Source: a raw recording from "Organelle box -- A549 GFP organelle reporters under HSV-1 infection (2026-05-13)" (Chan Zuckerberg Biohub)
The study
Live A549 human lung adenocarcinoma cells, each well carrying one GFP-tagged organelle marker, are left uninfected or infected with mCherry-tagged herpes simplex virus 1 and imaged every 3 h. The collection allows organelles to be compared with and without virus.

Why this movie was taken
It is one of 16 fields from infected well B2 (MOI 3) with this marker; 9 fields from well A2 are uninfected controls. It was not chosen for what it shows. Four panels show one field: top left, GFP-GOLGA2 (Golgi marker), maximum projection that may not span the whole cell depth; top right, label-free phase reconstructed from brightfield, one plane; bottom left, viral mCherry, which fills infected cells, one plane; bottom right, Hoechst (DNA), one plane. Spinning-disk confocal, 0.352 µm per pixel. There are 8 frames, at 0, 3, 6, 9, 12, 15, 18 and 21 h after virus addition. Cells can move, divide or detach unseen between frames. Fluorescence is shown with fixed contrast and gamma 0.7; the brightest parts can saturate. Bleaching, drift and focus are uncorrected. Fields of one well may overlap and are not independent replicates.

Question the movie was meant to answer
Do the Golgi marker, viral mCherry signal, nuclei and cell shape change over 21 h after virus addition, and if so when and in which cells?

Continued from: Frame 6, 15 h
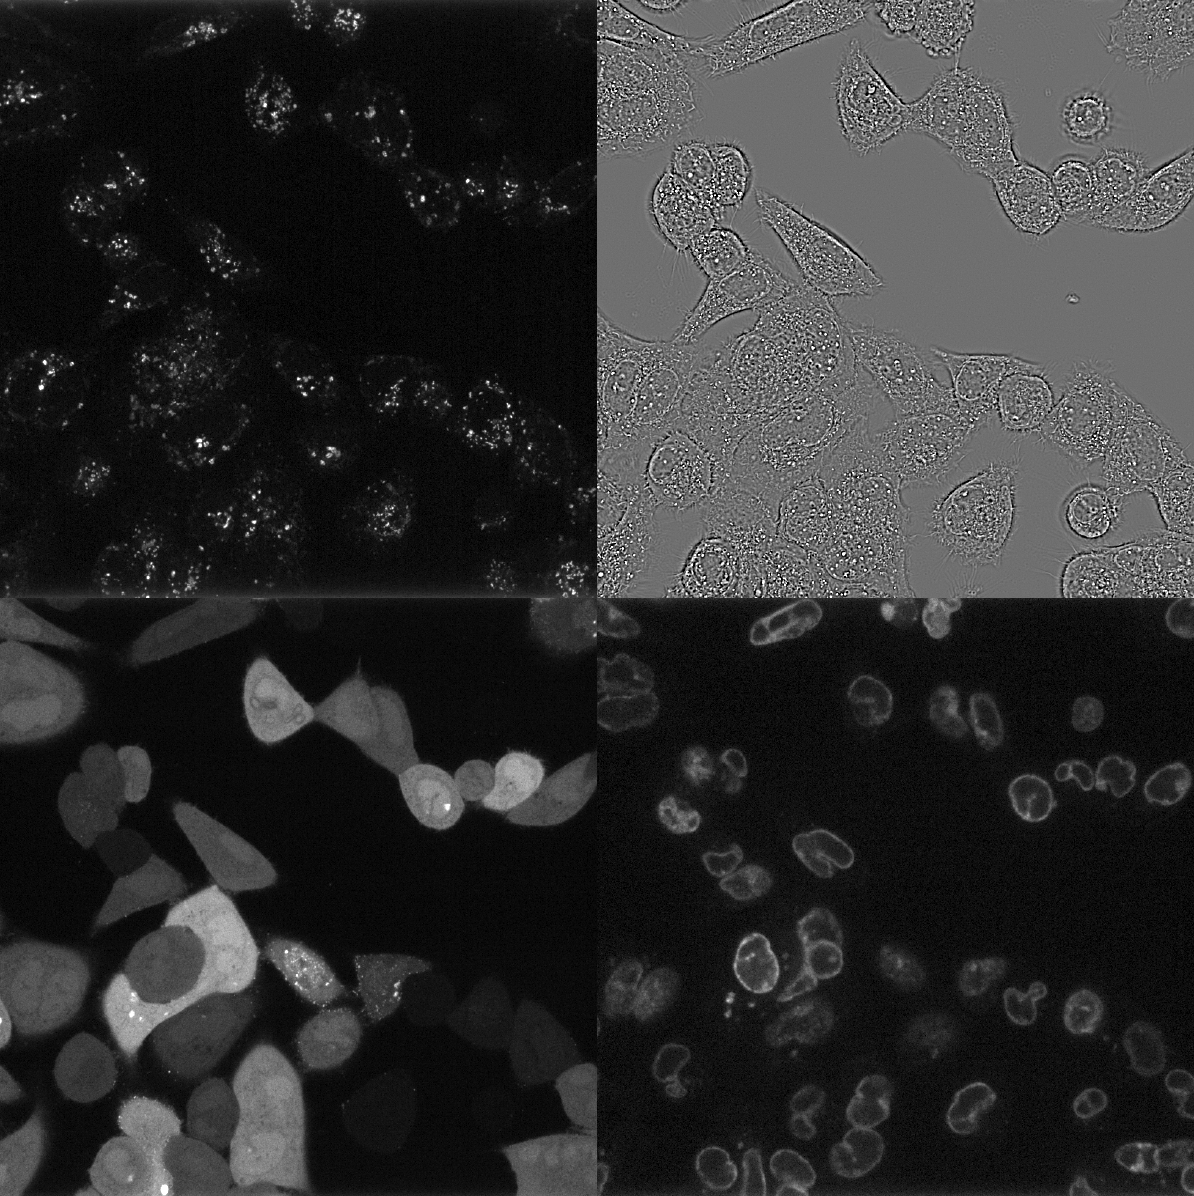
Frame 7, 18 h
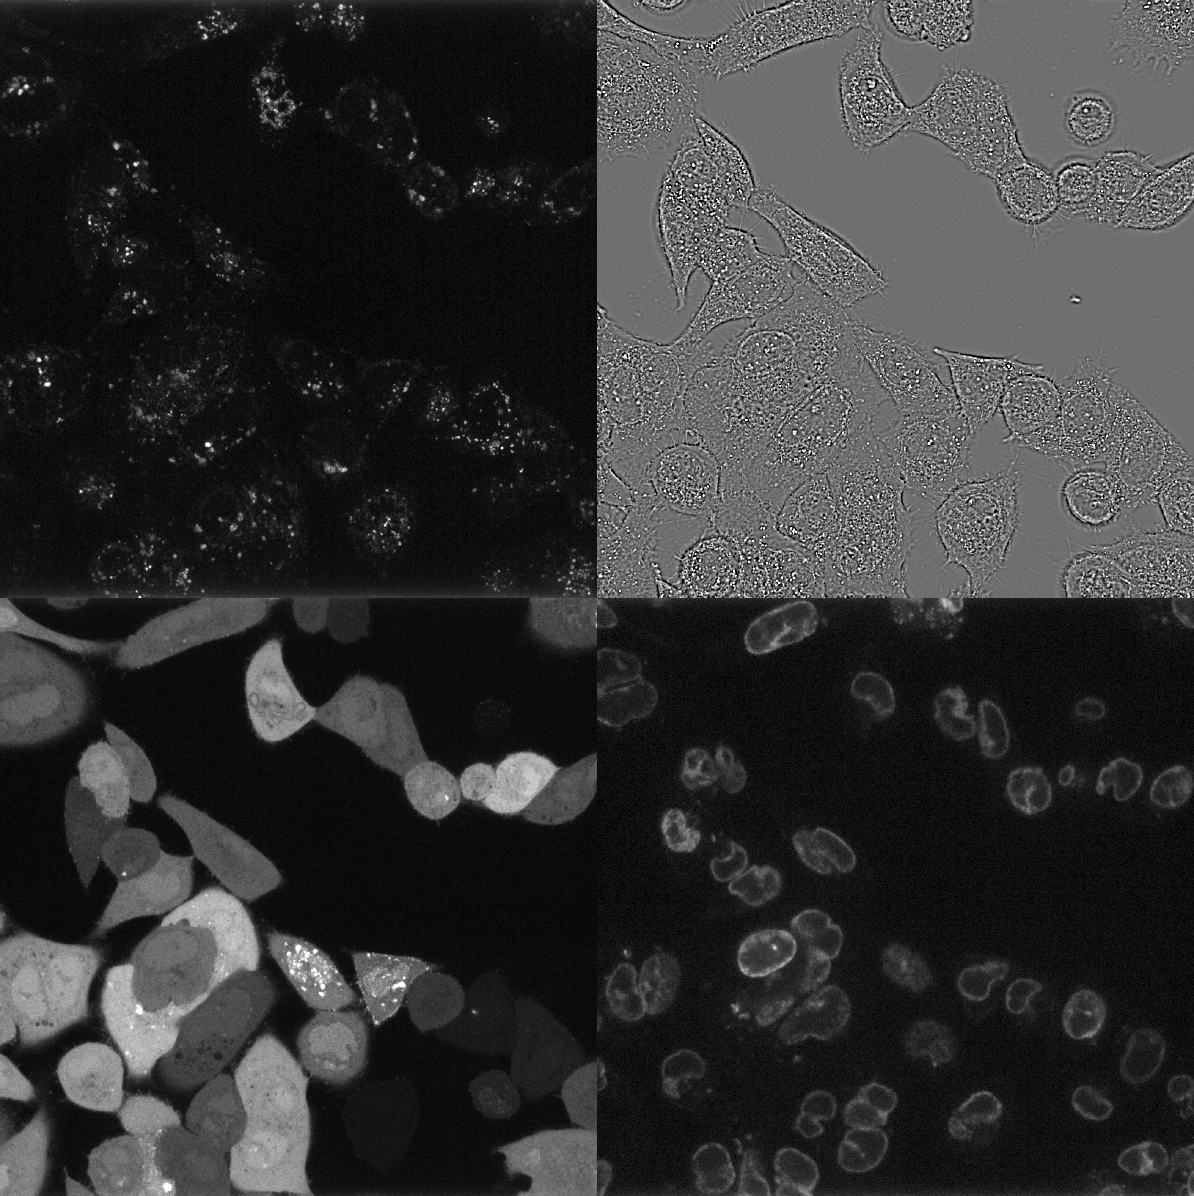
The late-expressing cells are catching up, and rising reporter levels now help separate true fusion from look-alikes. The left-edge pair brightens strongly and evenly around its two nuclei, one rimmed and one still with internal chromatin foci, so a syncytium that joined cells at different stages is likely there. In the small left cluster, however, one cell is now much brighter than its dim neighbour across a sharp border, so those two have not fused. The cell enclosed by the large syncytium also stays distinct.

The cell below the punctate pair concentrates mCherry in a sharply bounded, irregular nuclear area brighter than its cytoplasm. Yet its Hoechst shows no clear rim and its GOLGA2 keeps one cluster beside the nucleus, so strong reporter does not always bring the full remodelling. mCherry-excluding vacuoles become prominent in the dim cell beside the large syncytium, possibly from membrane stress.

GOLGA2 in the triangular upper-chain cell changes from spots to a net-like cluster, so dispersed fragments can regroup, though not into a normal ribbon; in most other cells it stays scattered. The left cluster flattens and spreads, so infected cells can still re-adhere. The isolated lower cell remains barely positive.

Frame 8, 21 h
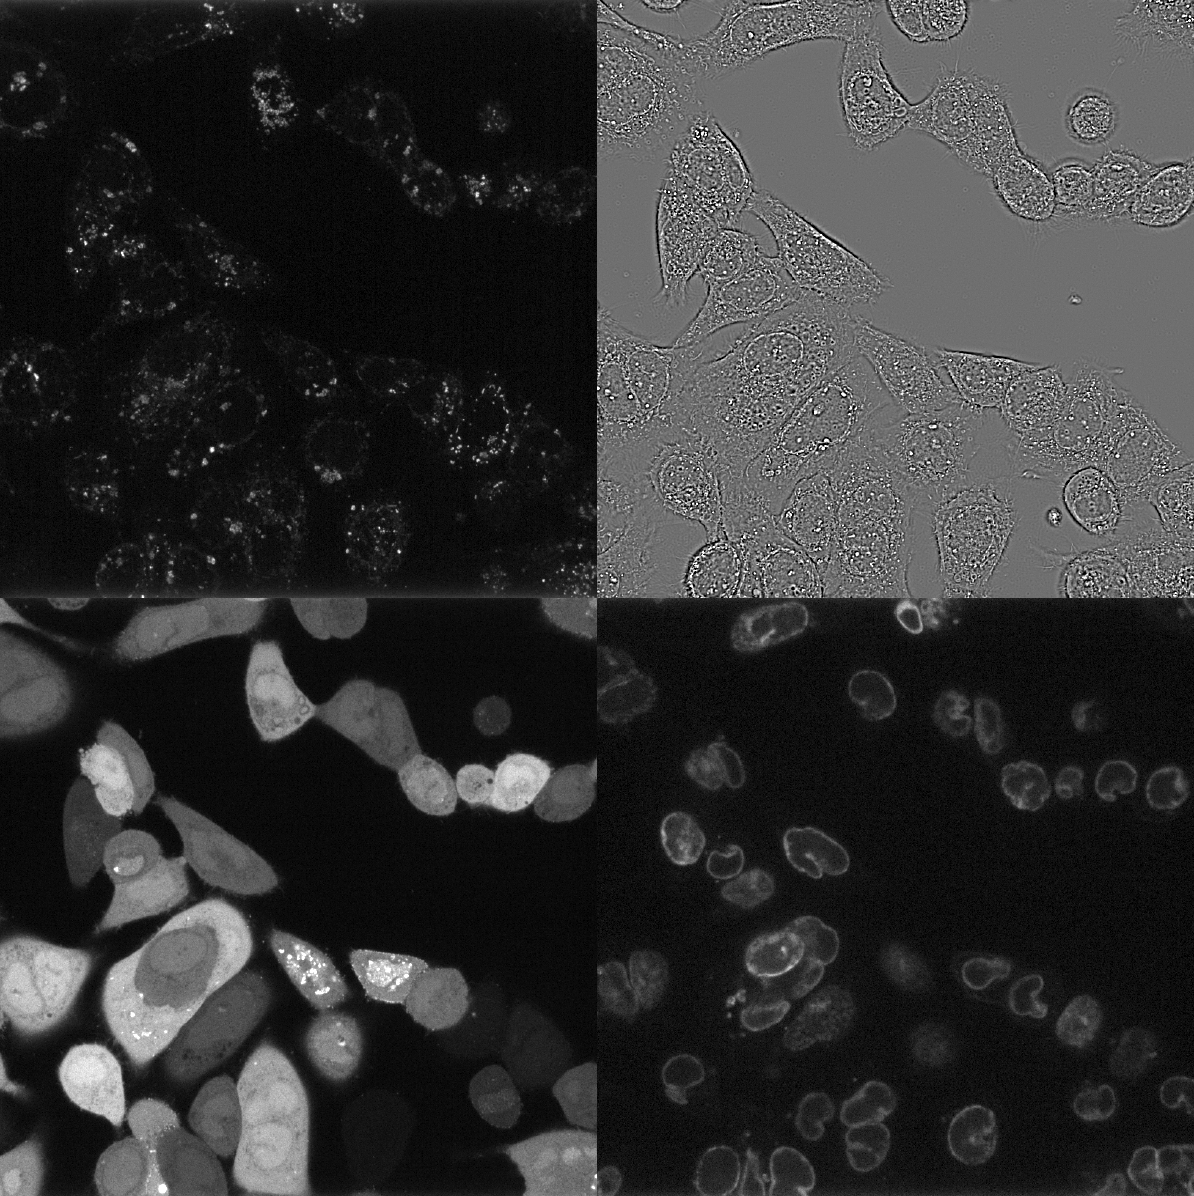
Infection has moved from recruiting cells to a late, slower phase in which remodelled cells mostly persist. Lagging cells still catch up: the round cell beside the punctate pair brightens clearly, and the isolated rounded cell near the upper chain, which blebbed and shrank earlier, becomes plainly positive. The isolated lower cell stays barely positive despite its remodelled nucleus, so reporter level remains a poor measure of infection's effects.

The large syncytium keeps mCherry puncta toward one end, so puncta are not unique to the punctate pair; late aggregation or vesicular uptake are both possible. Its enclosed cell and dim neighbour remain unfused. In the cell below the pair the nuclear mCherry area is less sharply bounded, but the cell's outline blurs too, so a focus shift probably explains it.

GOLGA2 stays scattered in most cells, and the triangular cell keeps its net around the nucleus; the cell below the pair still holds one cluster. In the top rounded pair the surface blebs are gone and both cells gain mCherry. One shows an oval nucleus with a bright chromatin rim and a hollow interior, as in other infected cells, while the other has only speckled Hoechst, which could be fragmentation or focus. Uninfected wells at this time have nearly filled their gaps and mostly keep compact Golgi and unrimmed nuclei, so these changes go with the infected well.

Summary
HSV-1 replicates in the nucleus and uses host membranes to assemble and exit, so infection should alter both chromatin and secretory organelles. At 0–3 h, these A549 cells form cohesive sheets, mostly with compact juxtanuclear GOLGA2 and ordinary nuclei, and none shows mCherry. By 6 h, the first cells become faintly positive. Some have rim-stained nuclei and scattered GOLGA2, while many cells contract, including negative ones; uninfected wells do not. By 9–12 h, expression strengthens and spreads unevenly. Chromatin moves outward, probably as replication compartments expand, as shown elsewhere with labelled compartments (PMC6832731), and ribbons break into spots. Other work also dates Golgi fragmentation to about 8–12 h and links it to capsids leaving the nucleus (PMC7948757). Evenly shared mCherry around several nuclei suggests syncytia, though many touching neighbours keep different levels. By 15 h, nearly all cells are positive, and through 21 h late cells catch up. Golgi stays fragmented in most cells; one regroups it into a net and another keeps a single cluster. Several infected cells flatten and re-adhere, and even one that blebbed and shrank persists and turns positive; no death is clearly shown. No single order is established: in the spindle cell the chromatin rim precedes full Golgi dispersal, while in an edge cell both nucleus and Golgi change before detectable reporter.

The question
Yes, all four change. mCherry is absent at 0 and 3 h, then detectable over about 15% of nuclei at 6 h, 40% at 9 h, 80% at 12 h and nearly all from 15 h. GOLGA2 goes from compact ribbons (0 h) to fragments in the first cells at 6 h and in most by 12–15 h, persisting at 21 h: separate labelled pieces rise about fourfold between 3 and 15 h. Three uninfected fields keep mostly compact clusters. Total GOLGA2 signal falls by roughly two thirds here but little in controls, so bleaching alone does not explain it. Rimmed nuclei appear at 6 h and are common by 12 h, and are not common in controls; overall Hoechst dimming occurs in both and is not a viral sign. Contraction starts by 6 h, including in mCherry-negative cells. Cell cover falls from about 76% at 3 h to 66% at 9 h and stays near there although individual cells re-flatten, while control cells spread and fill their gaps. Two other fields of the infected well behave alike, so the changes belong with infection rather than imaging. With one well per condition, a well effect is not formally excluded, and three-hour gaps blur order.

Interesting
1. Reporter level and remodelling can uncouple in both directions. The isolated lower cell and the right-hand edge cell stay dim to 21 h despite scattered GOLGA2 and, at some times, rimmed nuclei, whereas the brighter cell below the punctate pair keeps one GOLGA2 cluster and no clear chromatin rim. Weak late expression, a defective genome or uptake of reporter could contribute. The mismatch is clear; the cause is not. Staining for ICP4, ICP8 and a late glycoprotein, with viral DNA FISH, would test this.

2. A round cell stays sharply separate within the large syncytium from 12 to 21 h while gaining its own mCherry. It may resist fusion, through low receptor or different adhesion, or be engulfed or simply overlapping. Separation is fairly sure, enclosure less so. Z-stacks with a membrane dye, mixed two-colour cells and gB/gD blocking would distinguish these.

3. Bright mCherry puncta occupy one cell from 9 h, its neighbour from 15 h and one end of the large syncytium from 15 h. They could be reporter aggregates, lysosomes or transferred material. In the syncytium at 15 h, several coincide with DNA-bright specks outside the nuclei, which suggests engulfed debris there; those in the punctate cell do not. Puncta are clear, transfer is a guess. LAMP1 and capsid co-staining, faster imaging and coculture with marked recipients would test it.

